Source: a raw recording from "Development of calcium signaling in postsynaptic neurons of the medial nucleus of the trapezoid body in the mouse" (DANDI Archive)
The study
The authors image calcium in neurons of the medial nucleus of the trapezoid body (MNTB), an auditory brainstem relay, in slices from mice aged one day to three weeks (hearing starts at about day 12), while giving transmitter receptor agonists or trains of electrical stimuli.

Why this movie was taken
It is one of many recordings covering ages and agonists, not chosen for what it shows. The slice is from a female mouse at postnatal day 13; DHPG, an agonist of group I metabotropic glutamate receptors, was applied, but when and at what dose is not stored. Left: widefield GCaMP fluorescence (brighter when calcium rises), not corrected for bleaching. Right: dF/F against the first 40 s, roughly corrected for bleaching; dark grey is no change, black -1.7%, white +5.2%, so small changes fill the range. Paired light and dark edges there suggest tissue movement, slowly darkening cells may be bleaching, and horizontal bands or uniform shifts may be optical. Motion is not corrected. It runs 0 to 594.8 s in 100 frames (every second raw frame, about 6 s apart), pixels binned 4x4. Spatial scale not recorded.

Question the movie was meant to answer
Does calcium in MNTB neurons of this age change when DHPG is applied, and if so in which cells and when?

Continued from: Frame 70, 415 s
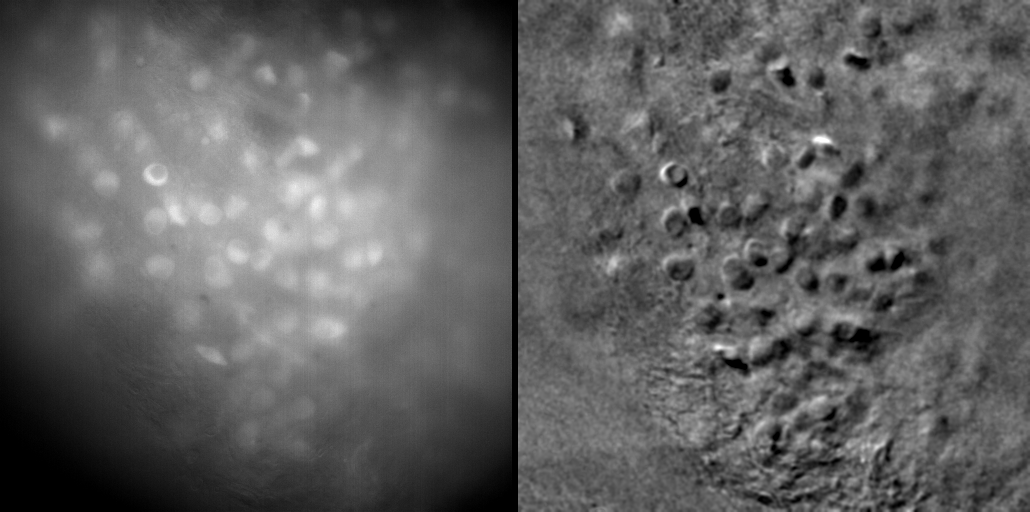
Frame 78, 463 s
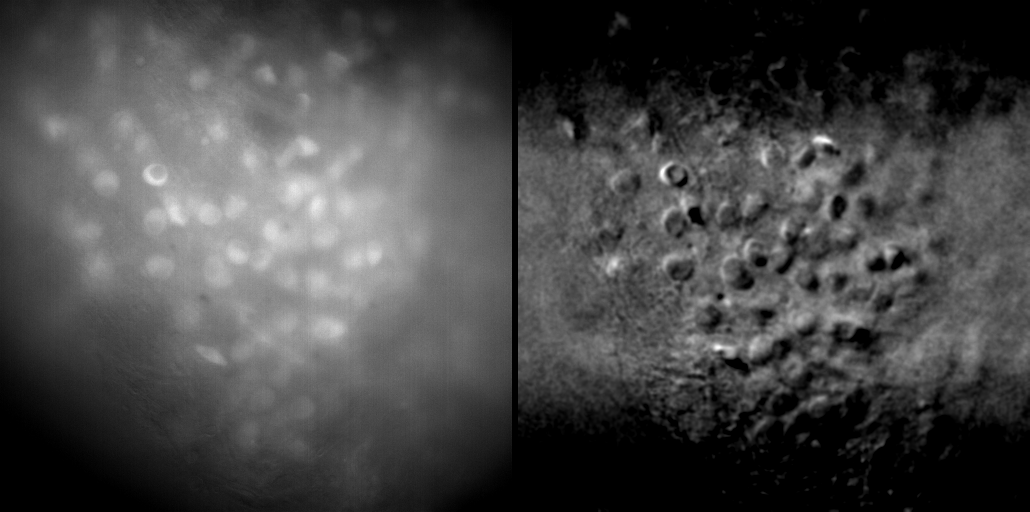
Most MNTB principal neurons remain without a calcium response of their own. From 421 to 457 s the whole cluster is readable, and the somata keep nearly the same dark bodies and light rims. IP3-driven release lifting many somata above their neuropil for tens of seconds should have stood out, although a weak, brief or diffuse rise could escape. The small cell on the flank opposite the blurred edge soma slowly gives back part of its excess, from about 0.9% to 0.7%, as a cell clearing calcium would.

In the neighbouring lateral superior olive, mGluR-triggered calcium responses seen at P0-4 are smaller by P20 (review, PMC7674593). A similar decline is possible here. However, the same review reports group I receptors on MNTB neurons that still depolarize them in adulthood, so quiet somatic calcium would not mean absent receptors. DHPG's arrival is still undated.

The fibres and spindle-shaped cell hold their relief, so the slice has not clearly shifted again. The blurred edge soma keeps its excess without a new rise.

At 463 s the upper and lower tissue dims within one sampling interval, somata and cell-free neuropil alike, while the middle changes little. This repeats the probably optical pattern and hides the neurons there.

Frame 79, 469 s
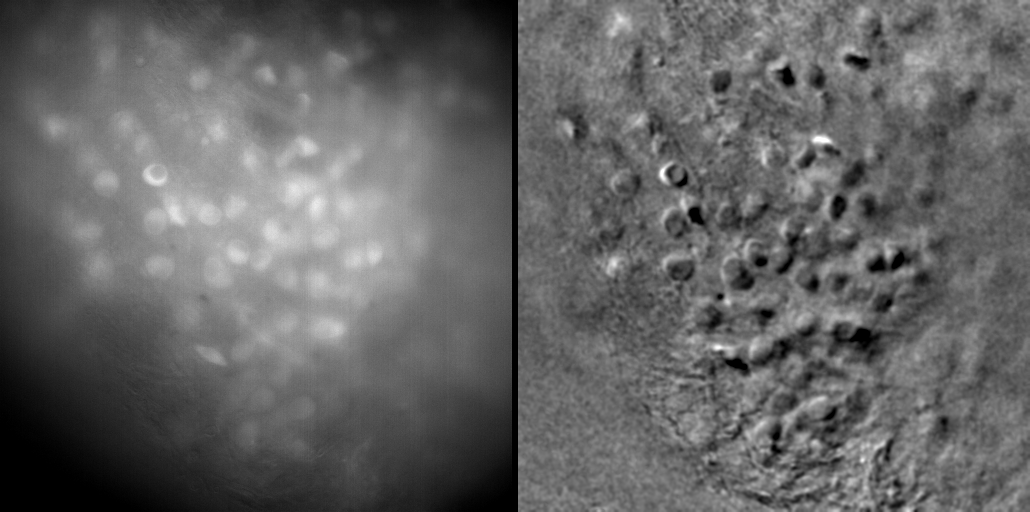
Most MNTB principal neurons show no calcium rise of their own between 463 and 469 s. The upper and lower tissue returns to near baseline within one sampling interval, with somata, fibres and cell-free neuropil recovering together, so this again looks like changing light rather than calcium re-entering cells.

The uncovered neurons show no clear sustained response. Several somata near the upper border are darker than the neuropil, and those at the lower end pair a light rim with a dark one, as do the fibres around them, which fits displaced, bleached tissue better than calcium filling the cell body. The blurred spot at the upper margin keeps the excess of about 1.7% that it built up between roughly 150 and 300 s, during the earlier slice shifts. It is therefore a long-standing local feature, not a new response, and a deep cell with raised calcium and one that drifted into focus would look alike.

The small cell on the opposite flank remains about 0.6% above its surroundings, still slowly declining. The central somata, spindle-shaped cell and blurred edge soma are essentially unchanged, so neither a new slice shift nor store release is evident.

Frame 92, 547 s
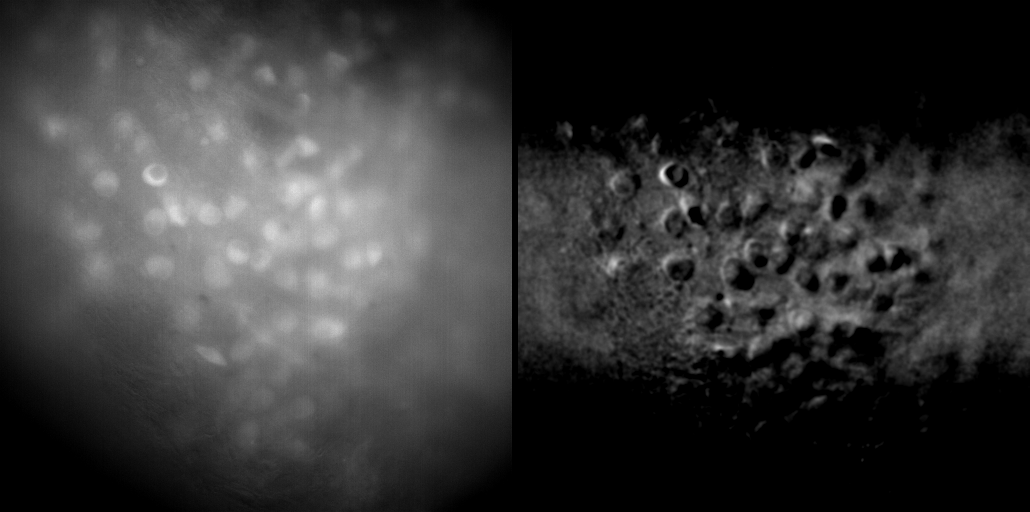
Most MNTB principal neurons still show no calcium rise of their own. Through 541 s the cluster stays readable and no soma newly brightens as a whole, which adds over a minute in which strong, lasting store release confined to neurons should have been seen. The whole field instead dims by about 0.9% between 469 and 541 s. Somata and neuropil fall together, so the somata look darker without losing much relative to their surroundings; slow slice creep deepens some dark edges.

The small cell on the flank opposite the blurred edge soma loses most of its remaining excess, falling from about 0.6% to 0.3% above its surroundings by 511 s. Its rise and decay have lasted nearly three minutes with little slice movement after 342 s, so a reversible calcium change in one cell is plausible, although a local focus change is not excluded.

At 505 s the outermost upper and lower margins lighten for one sample while the rest of the field dims by about 0.9%. The margins revert by 511 s, but the middle stays mostly dim. A disturbance that can take either sign across cell borders supports varying light over calcium signalling. At 547 s the deep dark bands return and hide the marginal neurons.

The blurred edge soma and the upper-margin spot keep their excess without growing, so neither suggests a fresh response to DHPG.

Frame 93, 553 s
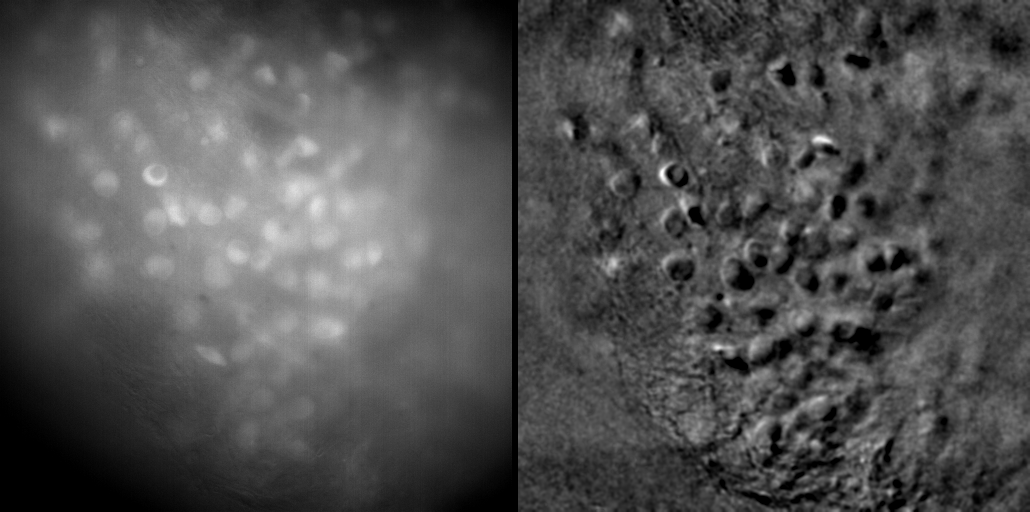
The MNTB principal neurons show no calcium rise from mGluR1/5 activation between 547 and 553 s. Somata, fibres and cell-free neuropil in the upper and lower tissue all recover to near baseline within one sampling interval, again as expected from varying light rather than store release or calcium entry.

The uncovered neurons carry no clear sustained response. Several near the upper border are darker than the neuropil. Some at the lower end look lighter, but mainly on one side with a dark edge opposite, like the neighbouring fibres, so displacement explains them better than calcium filling the soma. A brief response under the bands could have been missed.

The ring-shaped cell and central somata keep the same light and dark sides, so the slow creep shows no new step. The blurred edge soma and the upper-margin spot keep their excess, with no new rise to suggest a late DHPG effect.

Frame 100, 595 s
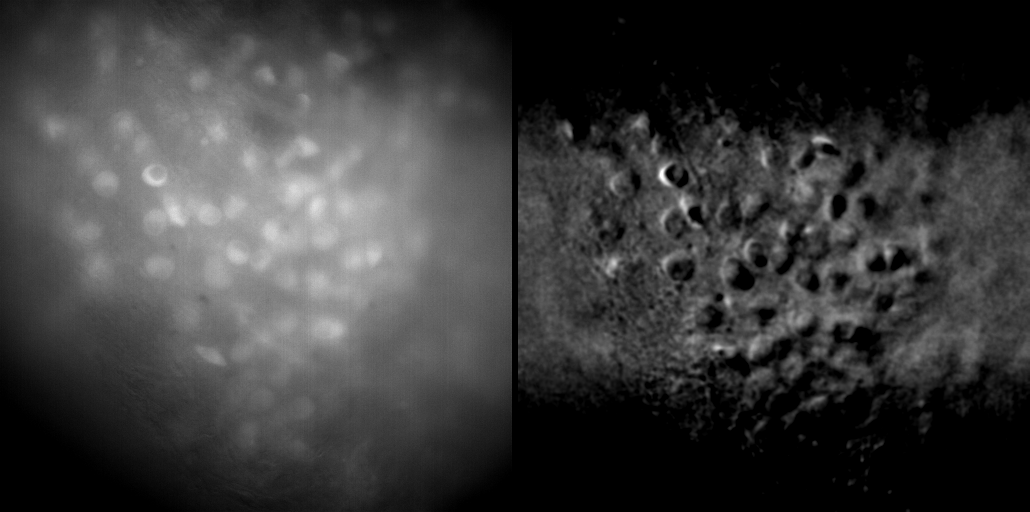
Most MNTB principal neurons reach the end of the recording without a calcium rise of their own. From 565 to 589 s the whole cluster is readable. No soma newly brightens as a whole, and the central cells, spindle-shaped cell and nearby fibres keep their relief, so the slice shows no new step. The blurred edge soma holds its excess to 595 s and the upper-margin spot to 589 s, neither rising further. The small cell that brightened earlier on the opposite flank stays within 0.2-0.3% of its starting contrast, so its change was temporary.

Somata and cell-free neuropil in the upper and lower tissue dim together at 559 s, lighten at 565 s, then dim deeply at 595 s, again probably for optical reasons. Neurons there cannot be judged at the end.

If DHPG reached these cells, strong, sustained store release confined to somata was probably absent from most readable neurons at P13. Weak receptor coupling, low IP3-sensitive stores or efficient calcium clearance could explain that. The one small cell, and the field-wide brightening that peaked near 373 s, remain possible but unproven responses. Without a known application time or a blocker, and with 6 s sampling, changing light, movement and bleaching, the movie cannot rule out small, brief or diffuse responses, or receptor signalling that does not raise somatic calcium.

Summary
MNTB principal neurons relay timed input from the calyx of Held, mainly through fast AMPA receptors at this age. DHPG probes a slower route, in which mGluR1/5 act through Gq and IP3 to release stored calcium or open cation channels. Most somata never rose above their neuropil in a way that fits this route. Two slow changes did occur together. The whole field brightened by about 2% from 300 to 373 s and sank back by about 505 s, equally in somata and neuropil. One small cell on the flank opposite the edge soma brightened as a compact body from about 340 s, stood about 1% above its surroundings at 372-409 s, and fell to 0.3% by 511 s.

Other local features were longer lasting. A blurred soma at the cluster's edge climbed to about 1% above its surroundings by 66-78 s, climbed again to about 1.7% at 114-144 s as the slice moved, and stayed near 1.8-2%. Blurred spots at the upper margin (from about 150 s) and on the opposite flank (186-204 s) also emerged during slice shifts.

The slice shifted at 120-144, 168-192 and 270-282 s, slid partly back at 324-342 s, then crept. Many somata darkened slightly relative to neuropil, most likely from bleaching and displacement. Marginal somata and cell-free neuropil dimmed together at 24-66 s, in single samples at 96, 114, 132, 144, 162, 234, 294, 318, 373, 391, 409, 463, 547, 559 and 595 s, and mildly at 336 s. These episodes were probably optical.

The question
The movie answers this partly. No calcium change can be firmly assigned to DHPG. The best candidate is the single small cell, whose rise at 340-391 s and slow decay came while the slice moved little and had no matching dark edge. Focus or an unrelated event could still explain it.

The field-wide brightening is harder to judge. Cell-sparse margins brightened about as much as the nucleus, which favours drifting light. But in a P7 DHPG recording of this dataset the response is itself field-wide, about 10%, with somata no brighter than their neuropil. A weak, diffuse response here therefore cannot be excluded. In an AMPA recording from this mouse, many somata do rise above their neuropil, by a median of about 1%; the 57 somata measured here changed by less than about 0.2% relative to neuropil across the field-wide rise.

A strong somatic response lasting tens of seconds was therefore probably absent from most readable neurons, if DHPG reached them. Small, brief or diffuse rises, and responses under the bands, could have been missed. Unknown drug timing and the lack of a blocker or positive control in this recording prevent a firm negative.

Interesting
1. The small cell's rise and three-minute return coincide with the field-wide brightening and its fall. Both could be a weak mGluR1/5 response with one stronger responder, or the overlap could be chance. Confidence is low to moderate for a real local calcium change and low for DHPG as its cause. Repeating a timed DHPG pulse with and without mGluR1 and mGluR5 blockers, while monitoring lamp output, would separate these.

2. The edge soma's ramp could reflect calcium loading in a stressed cell. Confidence is low, because its second climb and sharpening coincided with slice movement, which favours focus drift. Two-photon imaging with a calcium-insensitive red marker would separate the two.

3. Somata and fibres moved together in steps, which could mean slice swelling, settling or a change in bath flow. I am confident of the movement but not its cause. Structural z-stacks during vehicle switches, and with altered osmolarity, would test these; swelling should change the spacing between cells.

4. One soma is a sharp ring around a dim centre at 0 s, while others look filled or angular. The ring probably reflects indicator excluded from the nucleus. In neonatal cortical slices, GCaMP-filled neurons have been studied as calcium-loaded, injured cells (PMC11232372), but blur could also hide the nucleus here, so confidence is low to moderate. Confocal imaging with nuclear and viability dyes, followed by a depolarizing high-potassium challenge, would show which cells are healthy and able to report calcium.

